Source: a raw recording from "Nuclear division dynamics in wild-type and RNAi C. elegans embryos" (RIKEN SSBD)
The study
The collection consists of 3D time-lapse DIC recordings of early C. elegans embryos, either wild type or with one gene silenced by RNAi, made to measure nuclear division dynamics.

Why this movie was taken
It is one of many recordings in the collection, not chosen for what it shows, and may be uneventful. It shows one embryo after RNAi of kbp-1 (R13F6.1), a gene known from general knowledge to encode a kinetochore protein. The record lists a second kbp-1 RNAi embryo and wild-type (N2) embryos. Imaging is label-free DIC: there is no fluorescent marker, and grey levels reflect optical relief. The six panels are six focal planes of the same embryo, 3.5 µm apart, in reading order, so a nucleus can pass from one panel to the next. Scale 0.158 µm per pixel. There are 178 frames, 40 s apart, from 0 to 118.0 min; time since fertilisation is not recorded and anterior is not marked. Each frame was shrunk and divided by its median brightness, so overall brightness changes over time are not meaningful. 29 frames are missing and appear black. Only six planes are shown, so events between or outside them may be missed.

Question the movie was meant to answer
When and where do nuclei divide in an early embryo after kbp-1 RNAi, and do the timing, position and appearance of the divisions differ from wild type?

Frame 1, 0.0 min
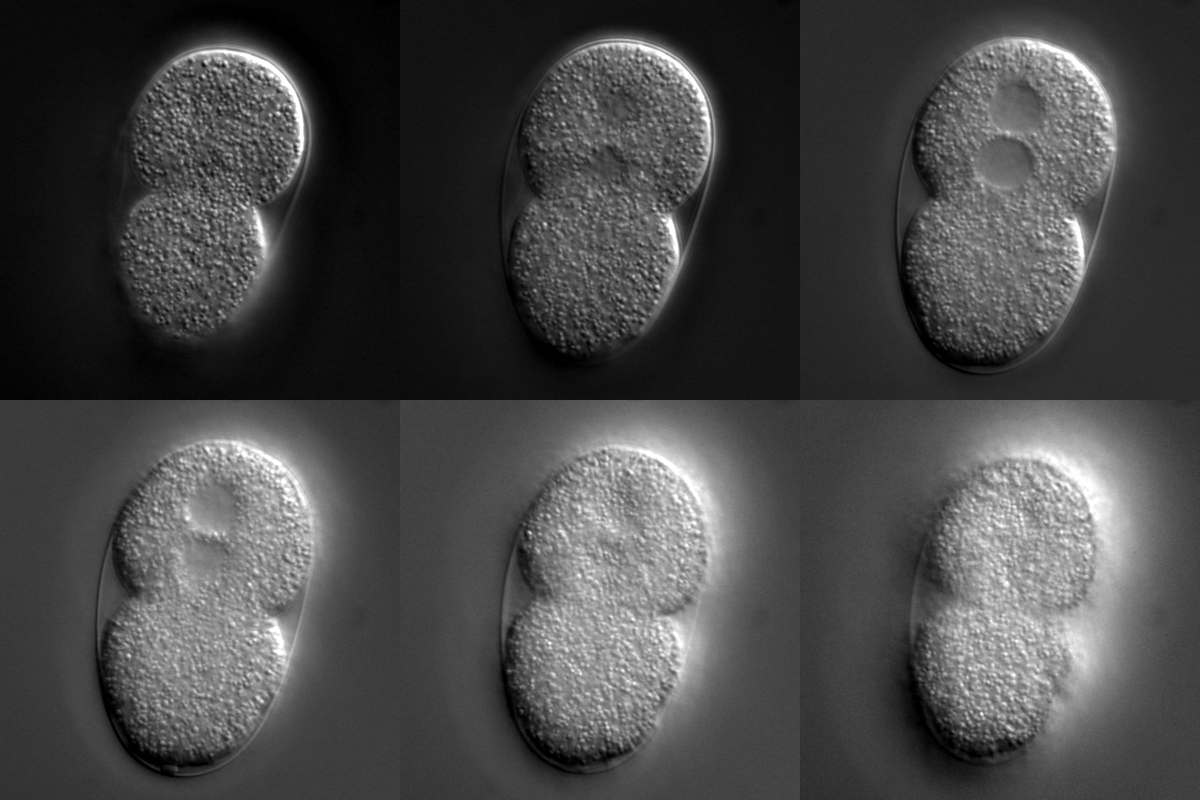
The system is a one-cell *C. elegans* embryo, a zygote inside its eggshell, shortly before its first mitosis. Yolk and lipid granules fill the cytoplasm and give the rough DIC relief; nuclei exclude them and appear as smooth discs. Two such discs, probably the oocyte and sperm pronuclei, lie almost touching in one half, clearest in the third and fourth planes. The deep waist is most likely the pseudocleavage furrow, a transient actomyosin contraction that accompanies polarisation, because granular cytoplasm seems to run through it with no dividing membrane and the other half has no visible nucleus. An abnormal two-cell embryo with both nuclei in one cell is less likely.

In wild type, the oocyte pronucleus travels along sperm-derived microtubules and the pair meets in the posterior half. The half with the pronuclei is therefore probably posterior, and the one nearer the waist probably maternal. The pair then centres, rotates and builds an asymmetric spindle that makes a larger AB and a smaller P1.

KBP-1 is the Nnf1-like subunit of the MIS-12 complex, which helps kinetochores bind spindle microtubules. Its loss should spare this migration but may disturb chromosome alignment and segregation, leaving misshapen or extra nuclei. Both pronuclei are still round and intact, so that test has not begun.

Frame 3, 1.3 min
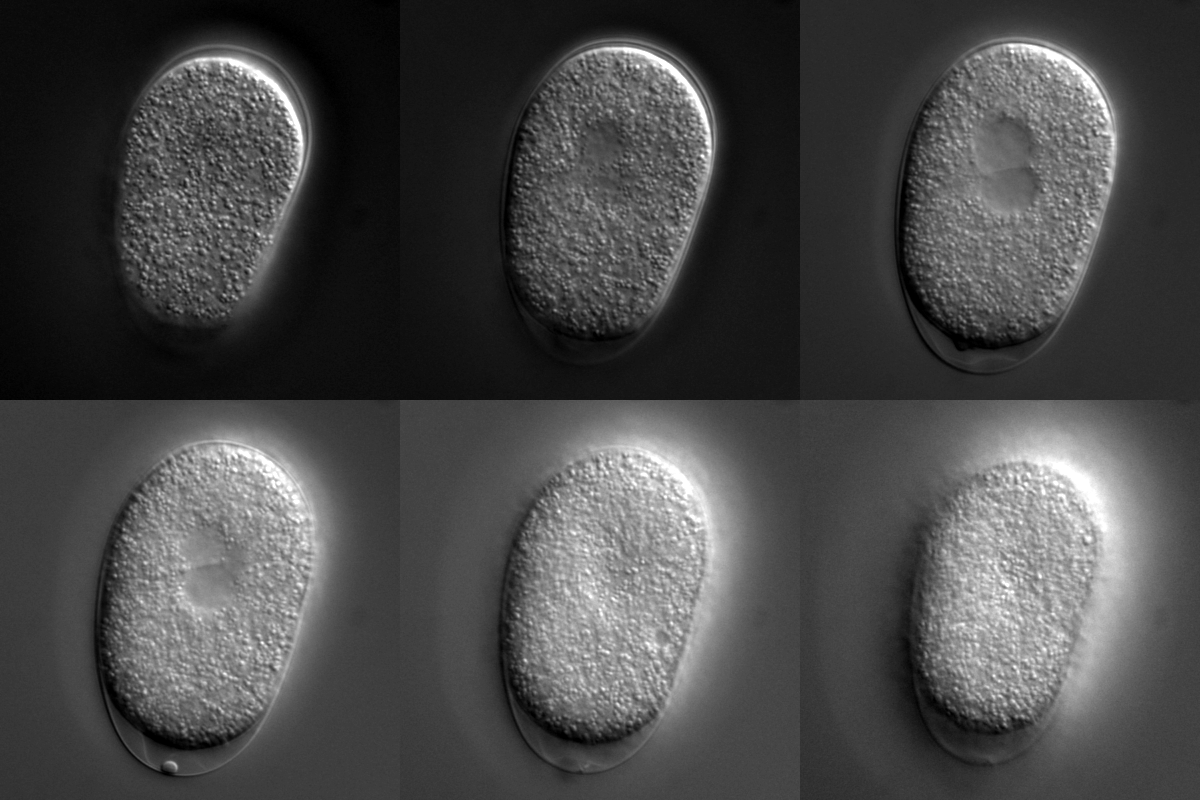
The pseudocleavage furrow has relaxed and the pronuclei have met. The deep waist is gone by 0.7 min, leaving one smooth, undivided cell, which confirms the one-cell reading. Actomyosin tension at the furrow has probably dropped as the cortex leaves its polarising phase. As the cell fills out sideways, its end away from the pronuclei pulls back from the eggshell. A small round body in that gap is probably a polar body, supporting that end as anterior.

The pronuclei first flatten against each other, then by 1.3 min share a thin, slightly tilted boundary. Both have shifted several micrometres toward the cell centre, so centration is under way, with little rotation in this plane. In wild type, dynein pulling on the sperm centrosomes' microtubules drives this; the centrosomes are not clearly resolved here. Both envelopes still look largely intact, so kinetochores have not yet been tested, and this pronuclear behaviour looks normal despite kbp-1 RNAi.

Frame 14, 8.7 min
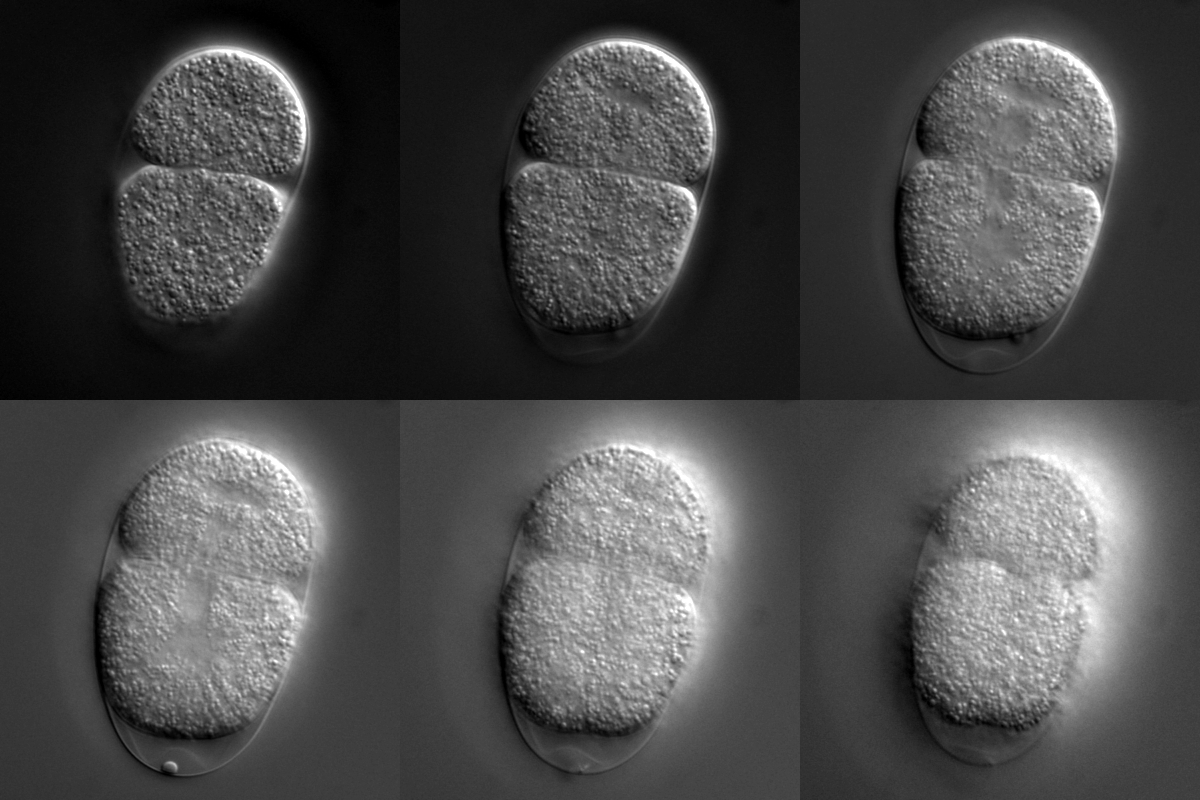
The zygote has completed the visible part of its first cleavage, giving a smaller cell on the pronuclear side and a larger one on the polar-body side. These are probably P1 and AB, supporting the earlier axis. By 2.7 min the pronuclei had centred. By 4.0 min their smooth area had shrunk and lost its sharp edge, consistent with envelope breakdown, and by 5.3–6.0 min a faint granule-poor zone along the long axis suggests a spindle. The furrow formed between 6.0 and 8.7 min, so polarity, spindle orientation and cytokinesis look broadly intact, at a pace close to wild type.

The curved clear band in P1 is probably its flattened centrosome, pulled by cortical dynein, as in wild type. Clear cytoplasm also lies near the division plane, with a streak toward it in AB, but neither cell shows a round nucleus yet. These could be midzone remnants or re-forming nuclei; lagging chromatin from weak kinetochore attachment is possible, but DIC cannot show it directly.

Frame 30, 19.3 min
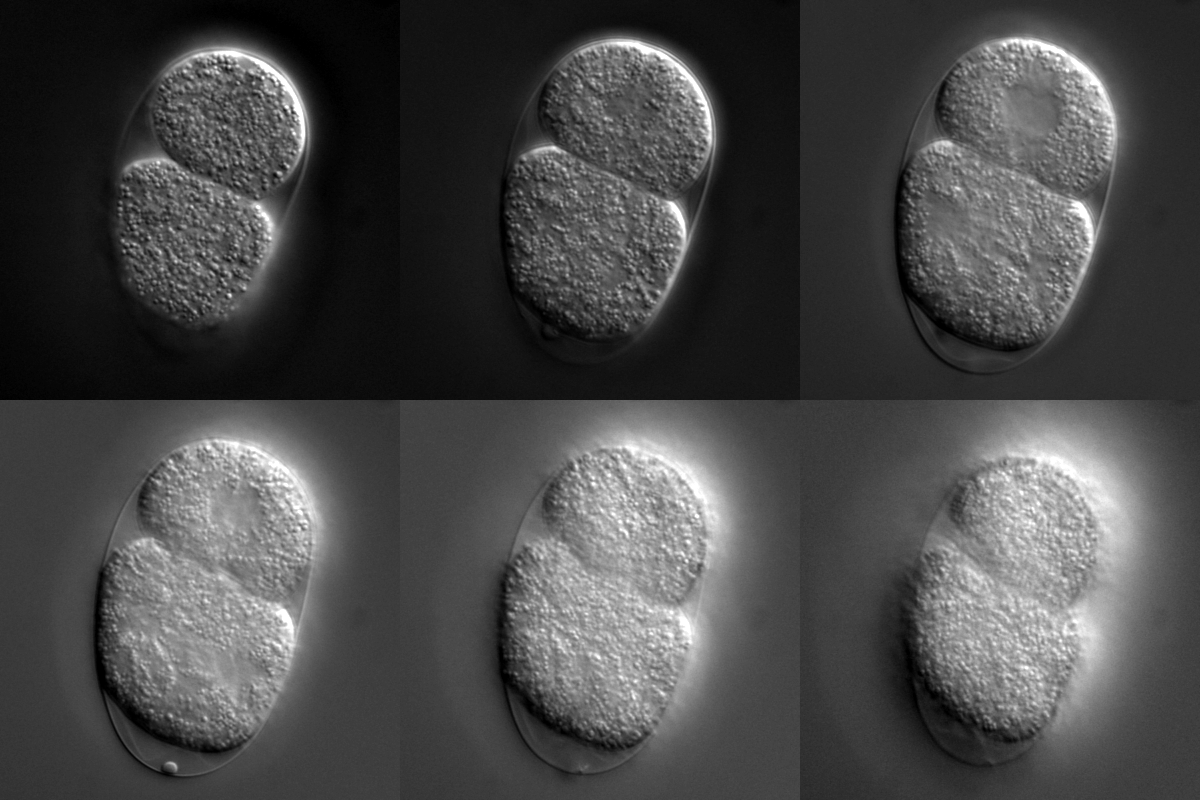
Both daughters have rebuilt nuclei and gone through interphase, and AB has now entered the second mitosis ahead of P1. Smooth nuclei re-form near the division plane in AB and off-centre in P1 by 9.3–10.0 min, each as a single disc that enlarges through 12.0 min. AB's nucleus then moves to the cell centre and is large and round by 16.0 min. Its edge blurs and its area shrinks by 17.3–18.0 min, consistent with envelope breakdown. By 19.3 min granule-poor streaks cross AB obliquely, probably a spindle, as the cell loses its round shape. AB's reshaping probably tilts the AB–P1 boundary within the tight eggshell.

P1 keeps a recognisable nucleus, now more central and less sharply outlined. A clear extension toward AB may be a centrosome region of an axially aligned spindle. AB also leads in wild type, through differences in cell-cycle regulators and checkpoint activity.

One main nucleus per cell, without obvious fragments, argues against gross missegregation in the first division, though small micronuclei could be missed.

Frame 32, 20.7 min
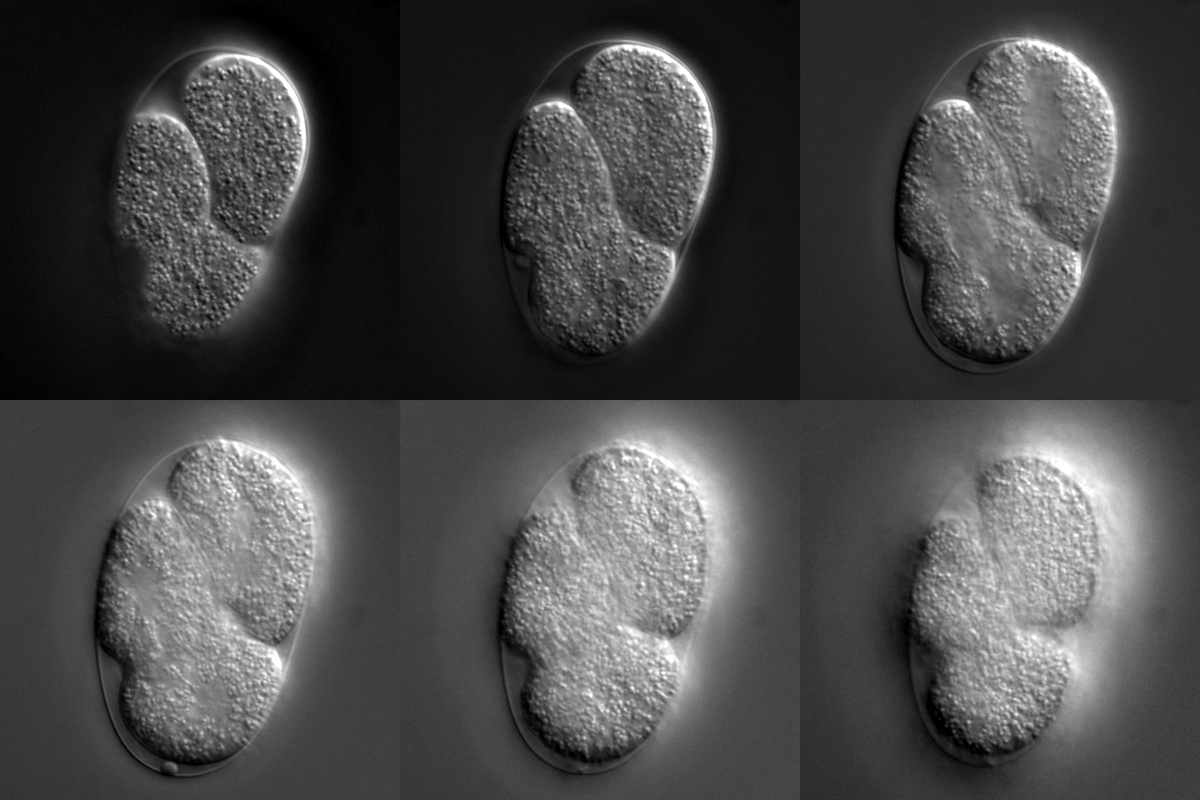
AB has moved into anaphase and begun cytokinesis. It stretches obliquely, with granule-poor areas, probably the spindle poles and their asters, toward both ends, and a furrow cuts in from its eggshell side between them. The furrow is still incomplete, with continuous cytoplasm linking the two lobes. The confined spindle has probably skewed as it lengthened, as in wild type, driving one lobe along P1's flank and leaving the other at the anterior end. These should become ABp and ABa, which would make the flank beside P1 dorsal.

P1 has also entered mitosis. Its round nucleus has given way to an elongated clear zone along the cell's long axis, consistent with envelope breakdown and an axial spindle, so it trails AB by a few minutes, as in wild type.

AB furrows roughly 3 min after its probable envelope breakdown, so there is no obvious mitotic delay. This does not show normal kinetochores: poles can separate without sound chromosome attachment, and the chromosomes are not resolved here.

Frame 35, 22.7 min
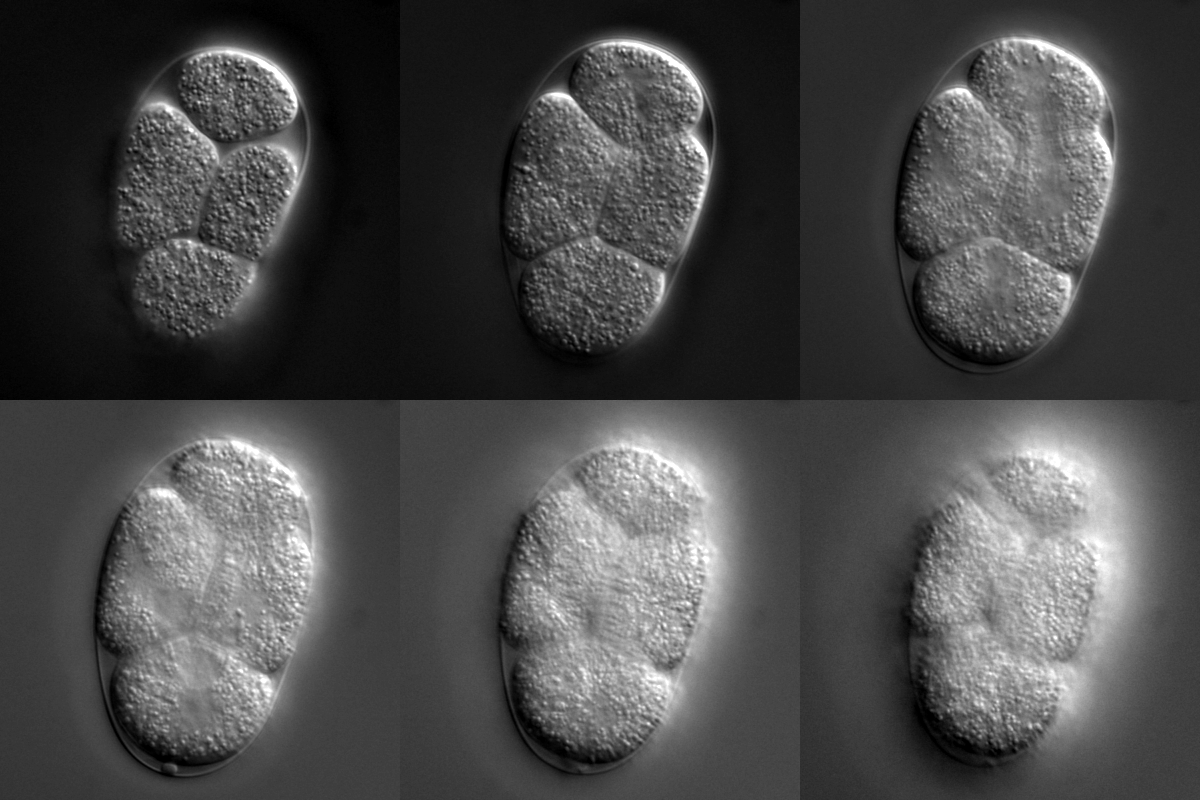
P1 has divided in quick succession after AB, bringing the embryo to an almost completed four-cell stage. The AB furrow closes first: by 22.0 min a membrane separates ABp from ABa in the upper planes. P1 is still unfurrowed then, but by 22.7 min it is cleaved in the uppermost plane, while clear cytoplasm, probably spindle midzone, still joins its daughters in the middle planes. Its contractile ring is therefore probably closing unevenly through depth.

The cut lies toward the posterior end, making a smaller P2 and larger EMS. This suggests that P1 kept its polarity and pulled its spindle posteriorly. P2 abuts ABp but not ABa, the wild-type rhombus that lets P2 signal to ABp through Notch.

P1's furrow follows AB's by about 2 min, close to wild type. Clear zones in the daughters are not yet distinct round nuclei, so segregation after kbp-1 RNAi cannot be judged until the envelopes re-form.

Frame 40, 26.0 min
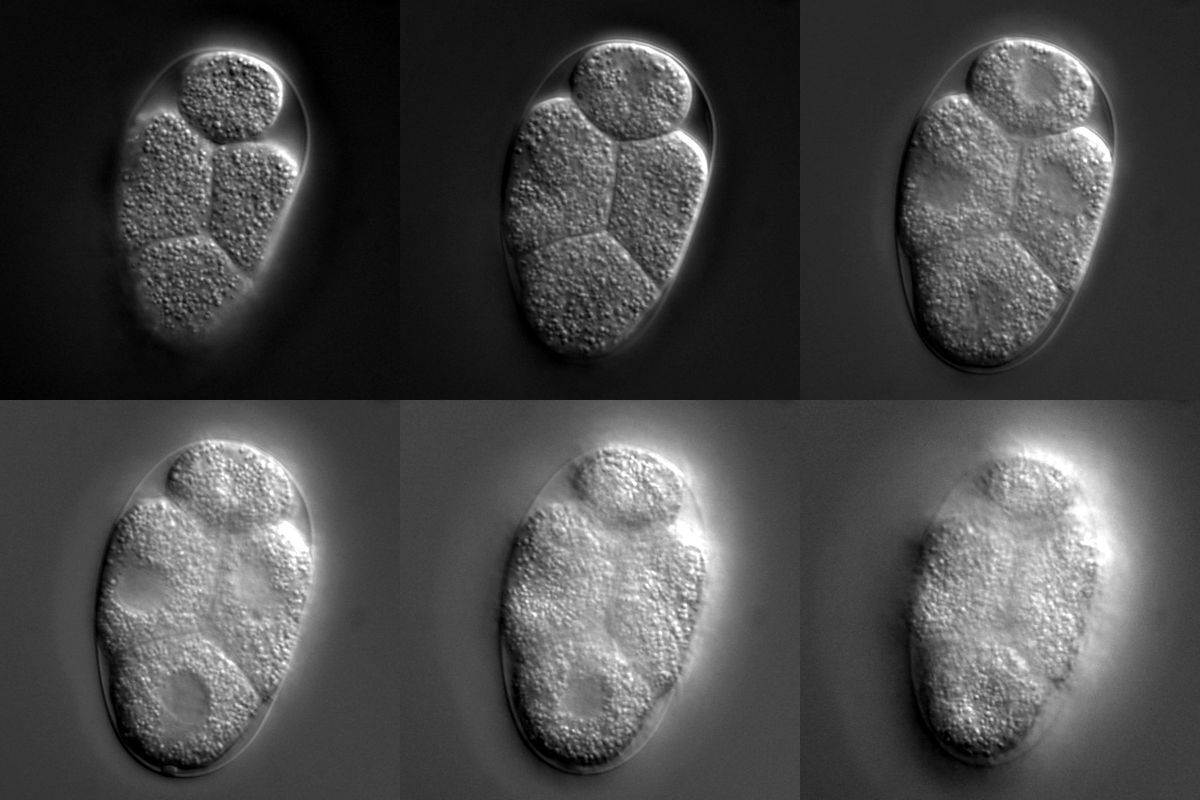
P1's cytokinesis finishes and all four cells leave mitosis, rebuilding nuclei as they enter interphase. By 24.0 min a boundary separates P2 from EMS in the middle planes, where clear cytoplasm had linked them. Nuclei are already recognisable by then in the older sisters ABa and ABp. By 26.0 min ABa has a large oval nucleus with a sharp edge, while EMS and P2 have fainter, less regular clear zones, consistent with their later mitotic exit. Nuclear import and chromatin decondensation probably drive the enlargement.

The cells also settle together: P2 rounds up, while the ABp–EMS contact lengthens and straightens in the upper planes. Falling cortical tension after cytokinesis and adhesion probably contribute.

Each cell shows one main nuclear area without obvious fragments, so severe missegregation is not apparent after two rounds of division. Knockdown may be partial, but small micronuclei or aneuploidy could escape DIC, and P2's irregular outline may simply reflect early reassembly.

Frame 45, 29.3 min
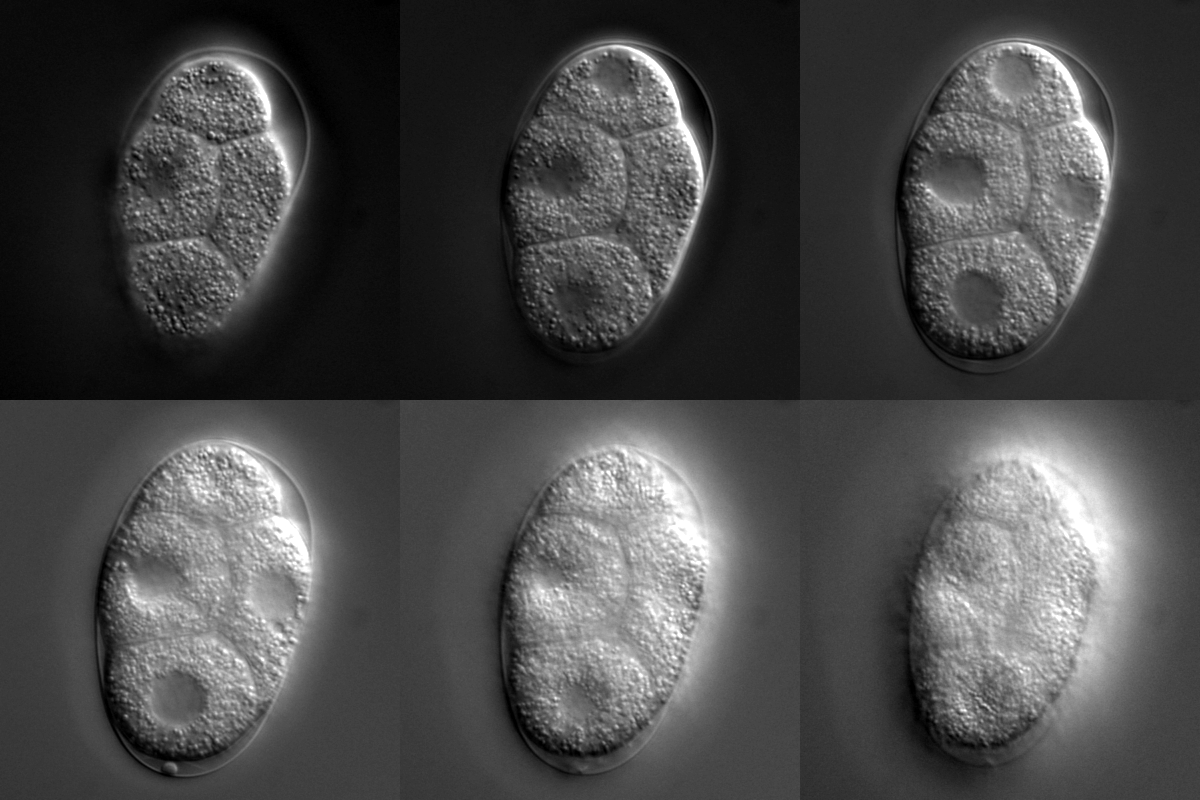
All four cells remain in interphase, and their nuclei mature rather than divide. ABa's nucleus changes from oval to round and sharp-edged, now extending from the third into the fifth plane. P2's irregular clear zone becomes a round nucleus by 29.3 min, supporting early reassembly as the reason for its earlier shape. Both middle cells, ABp and EMS, also have distinct nuclei. Continued import and chromatin decondensation probably drive this growth.

The cells meanwhile remodel their contacts. P2 flattens against its neighbours, closing the notch on one flank, while the straight ABp–EMS boundary bows as one cell rounds into the other. The rounding cell is probably ABp, as its nucleus was distinct earlier, but identity is not certain here. Adhesion and unequal cortical tension probably reshape these contacts.

No envelope breaks down and no extra nuclei appear, so kinetochores face no new test, and a strong segregation defect after kbp-1 RNAi remains unsupported.

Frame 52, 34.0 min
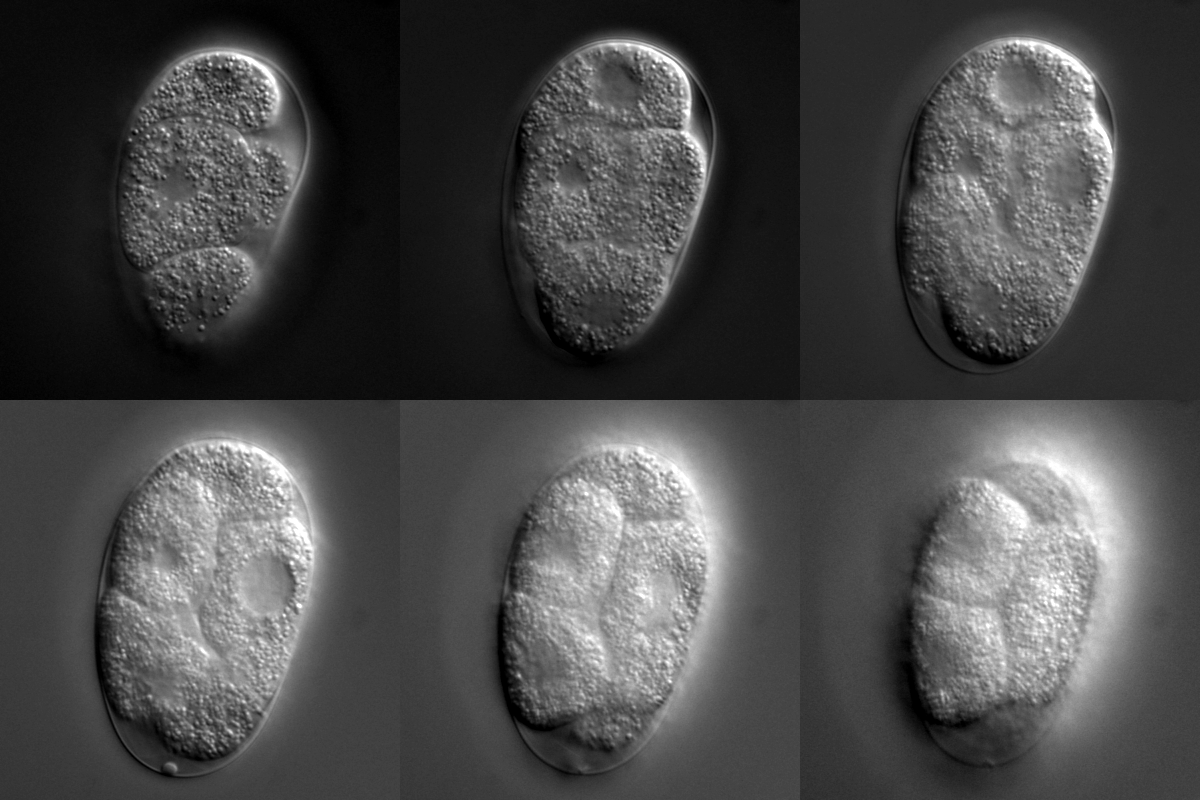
ABa and ABp pass through mitosis together, taking the embryo to about six cells. Both nuclei are still recognisable at 30.7 min. By 32.7 min they have shrunk to blurred clear zones, consistent with envelope breakdown, and by 34.0 min each cell has given rise to stacked daughters, one in the upper planes and one in the deep planes. The spindles therefore lay largely along the viewing axis, as expected for the left–right AB divisions. The furrows lie nearly flat to the view, so completion of cytokinesis is uncertain.

The deep daughters sit further posterior than their upper sisters, probably the spindle skew that begins left–right asymmetry in wild type.

EMS and P2 keep round, intact nuclei, so the lineages remain asynchronous. This supports the earlier call that the rounding middle cell was ABp.

Breakdown to division takes about 3 min or less, giving no sign of mitotic delay. The daughters' small clear areas may be asters or re-forming nuclei, so segregation cannot yet be judged.

